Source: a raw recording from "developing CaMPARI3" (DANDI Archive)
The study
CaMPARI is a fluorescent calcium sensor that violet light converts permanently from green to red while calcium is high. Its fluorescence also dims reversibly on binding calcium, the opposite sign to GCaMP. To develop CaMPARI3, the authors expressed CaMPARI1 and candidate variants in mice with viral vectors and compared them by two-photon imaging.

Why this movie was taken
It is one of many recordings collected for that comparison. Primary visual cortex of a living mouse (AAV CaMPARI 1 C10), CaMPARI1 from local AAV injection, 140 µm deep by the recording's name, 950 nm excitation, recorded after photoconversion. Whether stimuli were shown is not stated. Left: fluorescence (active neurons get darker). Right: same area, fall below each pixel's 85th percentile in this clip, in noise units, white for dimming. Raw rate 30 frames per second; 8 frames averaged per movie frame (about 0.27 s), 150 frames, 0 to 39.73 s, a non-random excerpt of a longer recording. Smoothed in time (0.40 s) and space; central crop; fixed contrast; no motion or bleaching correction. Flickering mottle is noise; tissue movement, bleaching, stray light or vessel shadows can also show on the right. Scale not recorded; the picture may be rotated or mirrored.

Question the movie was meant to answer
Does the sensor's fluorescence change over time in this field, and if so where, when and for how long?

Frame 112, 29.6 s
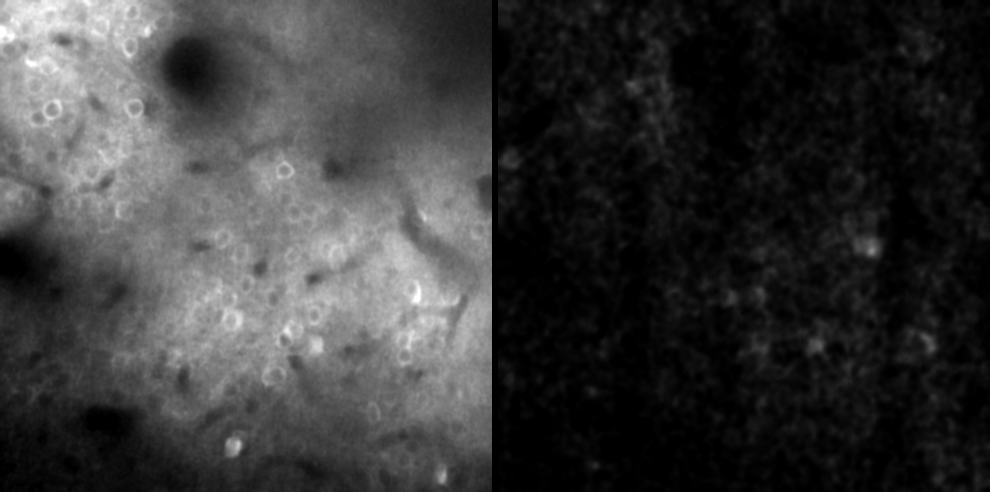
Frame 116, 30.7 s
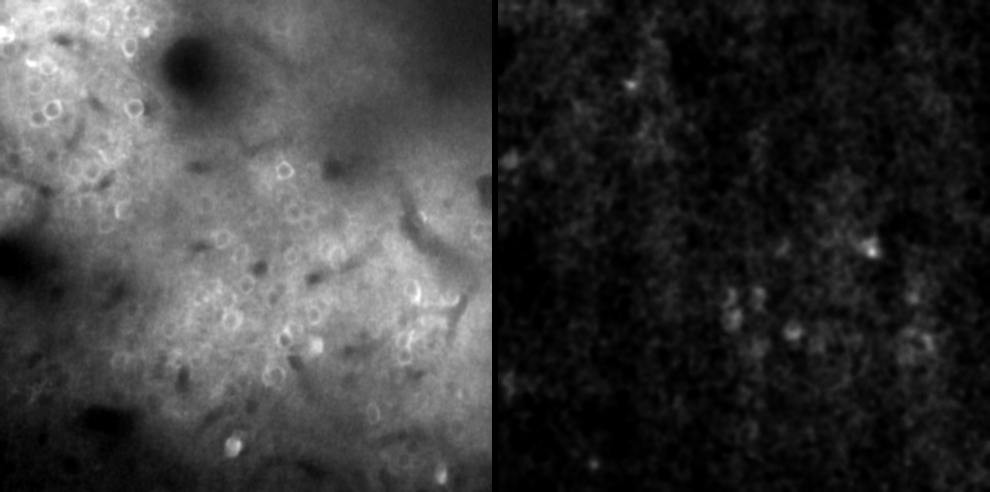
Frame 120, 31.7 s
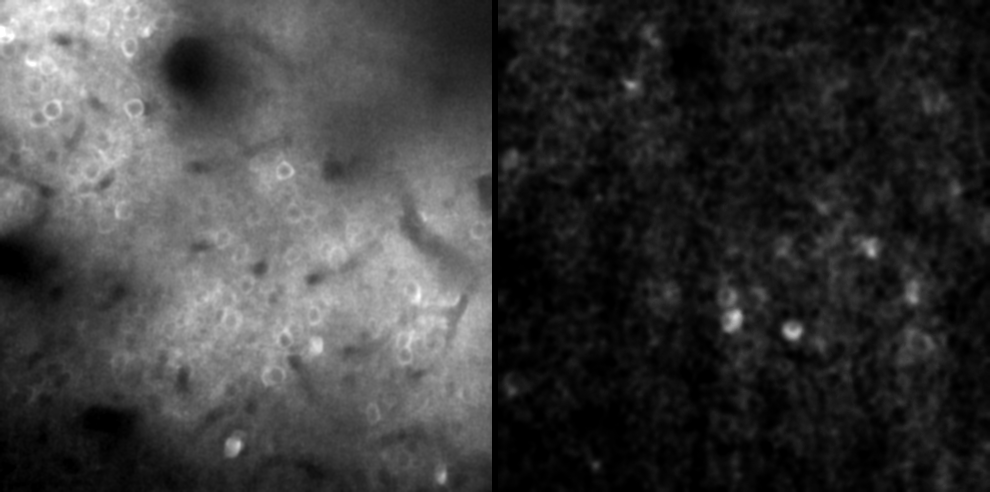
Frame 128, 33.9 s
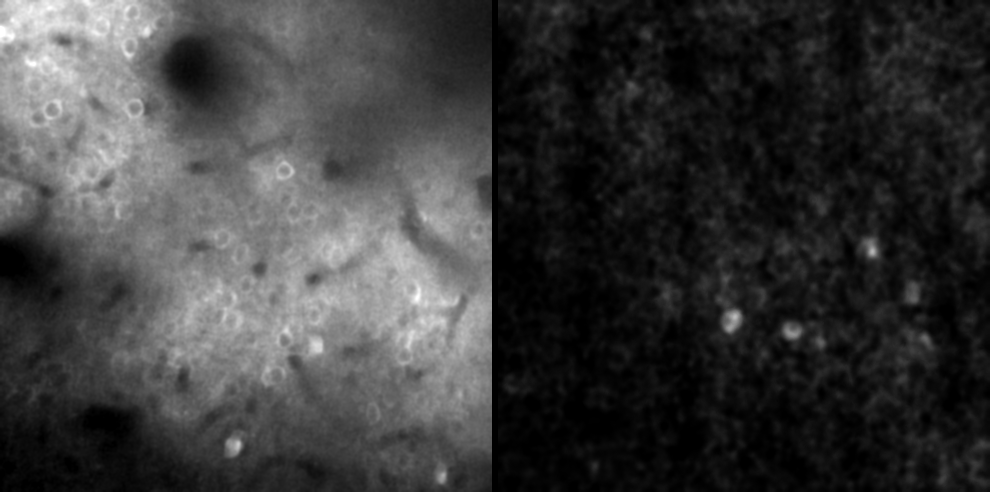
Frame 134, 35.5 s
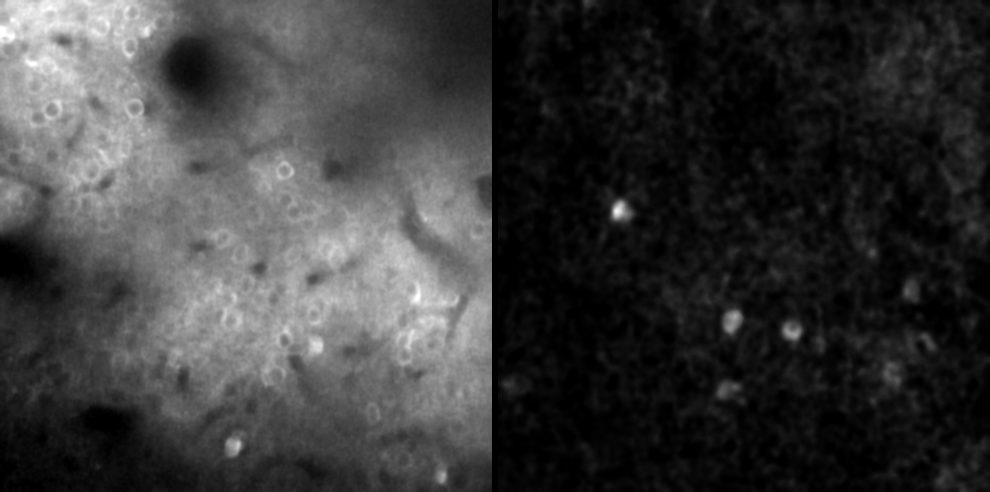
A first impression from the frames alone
The pair's third high-calcium state outlasts the neuropil response by about five seconds. Seen: the neuropil falls three times (about 5.6, 17.6 and 29.3 s) and begins to brighten roughly 4 s later each time. In the first two cycles the pair starts recovering close to that point. In the third, both somata stay dim to about 38.7 s, well after most of the neuropil response has eased, and then recover together while neuropil brightens by about 1%. The pair is also still dim at 0.0 s, more than six seconds after the fall that a 12 s cycle would predict, so a long tail may not be unique to cycle three. Inference: stimulus-related input may start the state, while recurrent activity, arousal, locomotion or spontaneous firing prolongs it. Slow sensor release alone fits poorly, because the final decline is about as fast as earlier ones.

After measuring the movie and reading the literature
Long dim state is shared with surrounding tissue
Two nerve cells in a mouse's visual cortex did stay in a high-calcium state about twice as long in their third episode as before, but the tissue around them stayed active just as long, so the cells did not outlast their surroundings as first thought.

What could not be tested comes first: there is no stimulus log, no running or pupil record, no spike recording and no calcium-insensitive control, and the clip ends before the third episode fully recovers. The cause of the long episode is therefore open.

Two ring-shaped neurons in this mouse visual cortex field dim strongly, and so have high calcium, three times in 40 s. The first reader said that their third episode lasts longer and outlasts the surrounding neuropil by about five seconds. The first half is right; the second is not.

The long episode is real in both cells. They stay 13-17% below baseline from 31 s to 38.5 s, against roughly 3-4 s at full depth before. Movement in the plane is at most a tenth of a pixel, and nearby rings stay sharp as these fade.

The neuropil does the same. Within 100 pixels, 97 of 97 tissue tiles were less than half recovered at 36-37 s and 94 of 97 at 37-38.4 s, with recovered fractions bracketing those of the cells. Tissue in the upper left does recover early; that and a brief lull at 35.2 s may have misled the reader. Across the other movies, 1 of 88 measurable cell-episodes lagged its neuropil by 4 s or more. Against me, drift correction gives the nearest neuropil a small late lead, the cells lag modestly in earlier cycles, and only three of six measurable cell-sites were prolonged in episode three.

What sets the rhythm? A single period and phase, counted from each recording's start, explains 68% of neuropil variance in six of six movies, peaking at 12.04 s; 0 of 2000 shuffles matched it. Only something timed from the recording start would do that. Published CaMPARI work with similar settings used 4 s gratings with 4 or 8 s of grey in lightly anaesthetised mice. I infer the same here, though 9640 frames do not divide evenly into 12 s trials.

On that timing the first two episodes begin to end at predicted grating offset, while the third runs about 5 s beyond it in these cells and most neuropil. Neuropil recovery 7-8 s after onset is 82%, 108% and 11%; such slow recovery occurred in 1 of 12 episodes elsewhere, in the same mouse. A spontaneous population event joined to the response, a direction-dependent response, or a vascular contribution (gratings dim even GFP) are all possible. The reader was right that slow sensor release fits poorly.

The nearest known work is PMC9871923, which reports the same dimming in V1; coherent neuropil responses, stronger under light anaesthesia, are also known. What remains is one prolonged, shared episode in a selected excerpt.

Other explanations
1. Pair-specific persistent firing after input ends (the first reader's framing). For: the pair stays below neuropil after subtraction; the somata lag in earlier cycles; drift correction gives neuropil a small late lead. Against: 97 of 97 surrounding tiles still dim at 36.0-37.2 s; a neuropil-driven model fitted on cycles 1-2 leaves no late excess, though it over-predicts the third fall by 6-9 points throughout, so it is weak support. Likelihood 0.06.
2. Long response to a particular grating direction. For: the lab's protocol uses 8 directions; three of six cell-sites are prolonged and three are not. Against: the pair's third response is shallower, and the extension lies beyond predicted offset. Not testable without a stimulus log. Likelihood 0.18.
3. Haemodynamic occlusion: gratings lower two-photon GFP fluorescence in V1. For: a dark-vessel region and upper-right tissue dim late and slowly. Against: 13-17% dimming confined to single rings is too local. As main cause for the pair 0.05; as part of the neuropil tail 0.35. No calcium-insensitive control exists here.
4. Movement. Against: shifts at most 0.1 px, neighbours sharp. But shift in y follows the dimming cycles slightly, and small axial movement is untested. Likelihood 0.03.
5. Slow sensor release. Against: in cycle 2 A recovers from -21% to -4.6% in about 3 s. Likelihood 0.03.
6. Bleaching. Peaks drift by about 1-2%, too little for a reversing 15% plateau. Likelihood 0.01.
7. Arousal or running. Not testable; less expected under light anaesthesia, which is itself inferred. Likelihood 0.12.

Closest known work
Nearest: PMC9871923 (passages opened): CaMPARI1 dynamic recording in mouse V1 at 950 nm, 30 frames/s, 4 s gratings with 4 or 8 s grey, light anaesthesia; dimming during stimuli reported. Same sensor, area, settings and sign. Differs: response averaged within the 4 s stimulus; no prolonged episodes or neuropil timing in the passages read. What is left as new is only one prolonged, shared episode.
PMC10570384 (passages opened): CaMPARI2, 4 s grating plus 8 s grey, 0.5% isoflurane with chlorprothixene. Same 12 s cycle; differs in sensor and aim.
PMC5519560 (passages opened): V1 neuropil responses to gratings are reliable and coherent over at least 200 um, more so under light anaesthesia; calcium time course more prolonged under anaesthesia. Same kind of shared signal; differs in sensors (OGB, GCaMP6s) and stimulus timing.
PMC12119086 (passages opened): gratings reduce two-photon GFP fluorescence by haemodynamic occlusion; a confound for the neuropil part.
PMC6202339 (passages opened): CaMPARI2 with gratings in V1.
PMC4338011 (abstract opening in search only): isoflurane raises correlations of spontaneous calcium activity in mouse V1.

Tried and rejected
Registering frames, changing cell radius and subtracting local neuropil did not remove the plateau. Only upper-left neuropil recovered early (half by 37.3 s), which with the 35.2 s lull may be what the first reader saw. The neuropil-plus-decay model fits imperfectly. An 8 s cycle was tested and explains none of the variance. The phase test was chosen after seeing the periods; the wide period scan and shuffle in a check were added to answer that. Per-movie periods alone scatter (11.2-12.9 s).
Tests that could not be run: alignment to a stimulus, running or pupil log; the full recording beyond this excerpt; cell-attached spikes; a calcium-insensitive control; axial motion.
Processing: 8-frame averaging and 0.40 s smoothing blur edges by well under a second and cannot make a 5 s plateau. The right panel's 85th-percentile baseline does not affect my left-panel measurements. The excerpt was chosen for its clearest dip, so dip size and the rate of long episodes are biased; the clip ends before full recovery.

